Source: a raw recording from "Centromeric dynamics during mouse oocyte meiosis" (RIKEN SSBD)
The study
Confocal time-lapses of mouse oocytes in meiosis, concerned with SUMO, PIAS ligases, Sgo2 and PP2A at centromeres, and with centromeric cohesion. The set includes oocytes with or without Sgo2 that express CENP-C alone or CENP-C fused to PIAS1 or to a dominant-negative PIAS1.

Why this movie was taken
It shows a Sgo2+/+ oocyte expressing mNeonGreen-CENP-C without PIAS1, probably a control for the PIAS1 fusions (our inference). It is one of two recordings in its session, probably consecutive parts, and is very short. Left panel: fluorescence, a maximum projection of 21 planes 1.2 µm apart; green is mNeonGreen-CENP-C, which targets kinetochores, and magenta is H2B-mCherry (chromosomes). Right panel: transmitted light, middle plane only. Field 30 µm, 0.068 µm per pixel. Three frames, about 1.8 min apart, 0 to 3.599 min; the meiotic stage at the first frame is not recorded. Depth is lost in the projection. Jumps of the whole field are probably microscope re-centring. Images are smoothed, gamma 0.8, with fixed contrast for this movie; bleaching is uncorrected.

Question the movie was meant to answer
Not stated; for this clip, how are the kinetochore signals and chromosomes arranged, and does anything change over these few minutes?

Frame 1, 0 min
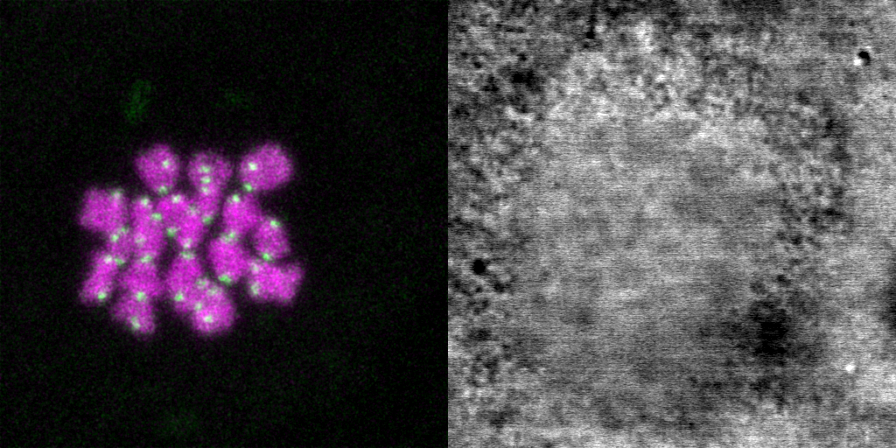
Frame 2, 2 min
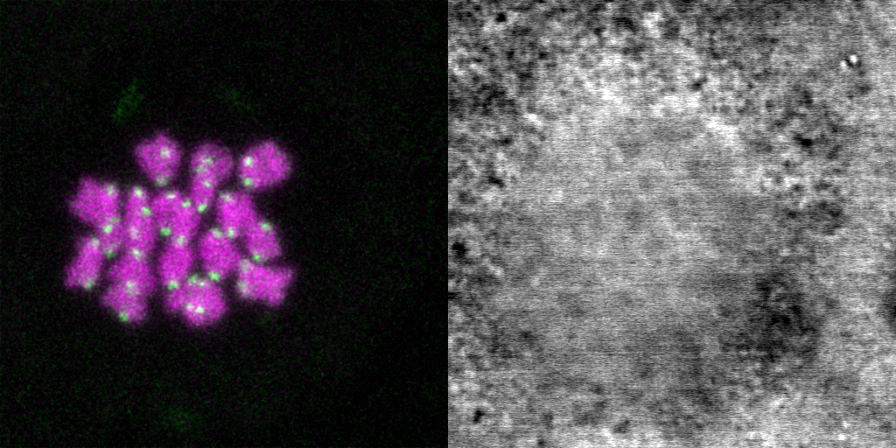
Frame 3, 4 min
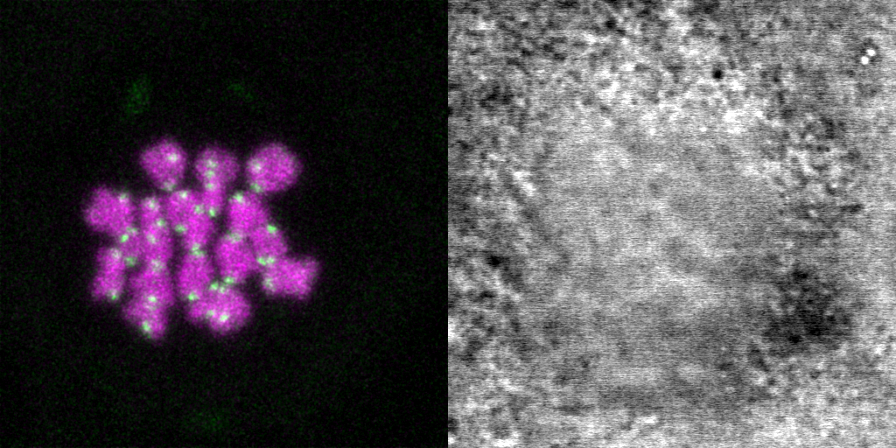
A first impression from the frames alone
Bivalents may be sorted by shape: compact, arms-out bivalents with close kinetochores at the rim, rod-like ones with wide kinetochores in the middle. Frames: several rim bivalents hold both CENP-C foci on their inner side, only about 1.3–1.5 µm apart, with a bulky or forked H2B mass pointing outward. Central bivalents are narrower and carry foci at their ends, about 2.5–3 µm apart. The difference lasts through all three frames. Established: in telocentric bivalents, a distal crossover tends to give a rod with widely spaced kinetochores, whereas a proximal crossover leaves kinetochores closer and long arms free to project sideways. Inference: crossover position and free arm length could bias where a bivalent sits on the spindle, with outward arm forces holding long-armed bivalents at the rim. Unequal tension, or tilt in depth, could produce the same spacing difference.

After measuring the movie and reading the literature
Bulky, arms-out chromosome pairs at the rim
In one clearly resolved mouse egg in its first division, 7-8 of 9-11 chromosome pairs at the edge of the group had their bulk off to the side of their kinetochores, usually facing outward, against 1 of 9-11 inside; in the original clip this was only a weak trend (3 of 9 against 1 of 11), and its kinetochore-spacing difference depends strongly on viewing angle.

Needed but impossible here: 3D spacing, chromosome identity, crossover sites and Kid inhibition. The cause is therefore untested.

The clip shows 20 bivalents of a mouse oocyte in meiosis I, seen obliquely. The first reader proposed that compact, arms-out bivalents with close kinetochores sit at the rim and rods with wide kinetochores in the middle.

In the clip itself this is weak. Chromatin lies clearly to one side of the kinetochore axis in 3 of 9 rim and 1 of 11 inner bivalents in frame 1, and 5 of 9 versus 2 of 11 in frame 3, neither significant. Mean offset is larger at the rim in two of three frames (p 0.04, 0.16, 0.04), and simulations with symmetric bodies do not produce that difference. Spacing is 1.95-2.02 versus 2.44 µm with wide overlap (p 0.03-0.10); with unambiguous pairs, p 0.06-0.10. A stricter rim definition removes every rim-inner difference in the clip. No ring is resolved there.

A second oocyte of the session, cenpc_1_L6, is clearer because the plate turns. In oblique views 8 of 9 rim against 1 of 11 inner bivalents (frame 133), and 7 of 11 against 1 of 9 (frame 135), have sideways chromatin, mostly outward (7 of 8 and 6 of 7). All 4 closed rings are at the rim. At frame 139 the mean difference is not significant. Short rods also sit at the lower rim. Six of 6 followed rim bivalents were still at the edge about an hour later, by eye.

Could projection produce this? For spacing, largely yes: one rim ring reads 3.68, 1.84 and 4.34 µm, and one rim rod 2.84, 2.20 and 5.45 µm, as the plate turns. Against that, two rim bivalents stay short in every view. For shape, projection is less likely, since holes and inward kinetochores persist in successive views, but overlap in the interior can hide arms there, and no z-stack was available to exclude it.

The nearest paper opened, PMC12457643, reports no spatial bias in inter-kinetochore distance in control mouse oocytes, against a true spacing difference, and suggests stronger polar ejection force outside. It cites a 2024 study whose title announces a size-based spatial pathway (not opened). Large bivalents ringing small ones is an established pattern elsewhere (PMC6341045).

My reading: a shape-position bias is probable, measured clearly in one oocyte and weakly in another; the spacing claim is mostly projection. Size sorting or arms splaying into free space could explain the bias without crossover position. What is left as new is small: 4 of 4 rings at the rim in a single oocyte.

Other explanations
A) Position makes shape: free space at the rim lets any arms splay outward. For: not excludable without chromosome identity. Against: closed rings (4 of 4 at the rim in one oocyte) are probably intrinsic, and two short rods at the lower rim do not splay. Likelihood 0.35 as main cause.
b) Size sorting. For: title of Takenouchi et al. 2024 (only cited); large-outside order in other taxa (PMC6341045). Against: segmented area does not correlate with edge distance in any of the 6 measured frames (rho -0.07 to -0.22, all p>0.3), and under the strict rim definition rim bivalents of cenpc_1_L6 frame 135 are smaller and narrower (n=2; 4.4 vs 8.3 µm2, 1.7 vs 2.6 µm, p=0.02). Area is a weak measure where bivalents overlap. Likelihood 0.35.
c) Crossover number or position itself. For: rings at the rim. Against: no crossover marker; confounded with length; 4 rings in 1 oocyte. Likelihood 0.12.
d) Pairing, segmentation or definition effect. For: about half of main pairs ambiguous; strict rim definition removes the effect. Against: symmetric null and shapes plain by eye in cenpc_1_L6. Likelihood 0.18 as sole cause.
e) Lower tension at the rim. For: unstretched outer bivalents when KIF11 is reduced. Against: absent in that paper's controls. Likelihood 0.15 as a contributor to spacing.
a-d compete for the shape bias; e concerns spacing only.

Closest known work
PMC12457643 (opened; Kif11-haploinsufficient mouse oocytes) is the nearest paper opened. Same: compares bivalents in inner (<5 µm) and outer regions of the mouse oocyte metaphase I equator and proposes stronger polar ejection force outside. Differs: controls show no spatial bias in inter-kinetochore distance, against the first reader's spacing claim; the passages read do not treat bivalent shape. It cites Takenouchi et al. 2024 Science, 'Live chromosome identifying and tracking reveals size-based spatial pathway of meiotic errors in oocytes', which my searches did not return and I did not open; judged by title and citing statements only, it is probably the nearest precedent.
PMC6341045 (opened). Same: large bivalents form a peripheral ring around minute ones in one butterfly's meiotic metaphase I, and this 'reptilian' order is described in many taxa. Differs: species, sex and size rather than ring/rod shape.
Left as possibly new: ring-shaped bivalents specifically at the rim, 4 of 4 in one oocyte.

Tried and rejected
- Strict rim definition (kinetochore midpoint <2 µm from hull): 2-3 rim bivalents per frame; no spacing difference in any frame, and no shape difference except frame 135 of cenpc_1_L6, where rim bivalents were smaller and narrower (p=0.02), against the claim. I replaced it because outward arms push the hull away from kinetochores; that choice came after seeing the result and favours arms-out bivalents being called inner in the strict version.
- The outside-facing definition gives the positive result, so the finding is definition-dependent.
- Outward displacement vs edge distance: not significant in any frame (rho -0.25 to -0.42, p 0.06-0.29). Spacing vs edge distance: rho 0.49-0.52 in main (p 0.02-0.03), but 0.14-0.32 and not significant in cenpc_1_L6.
- Spacing vs sideways offset: not significant in main (rho -0.21 to -0.36); negative at frames 133 and 135 (p<0.01); absent at 139.
- Sgo2-/- movie: too crowded. Short movies L5 and L6: not pairable.
- Artefacts: 35-48 saturated green pixels per frame; chromosome channel saturated in 0.02%. No z-stacks. Pairing and rim calls were not blinded.

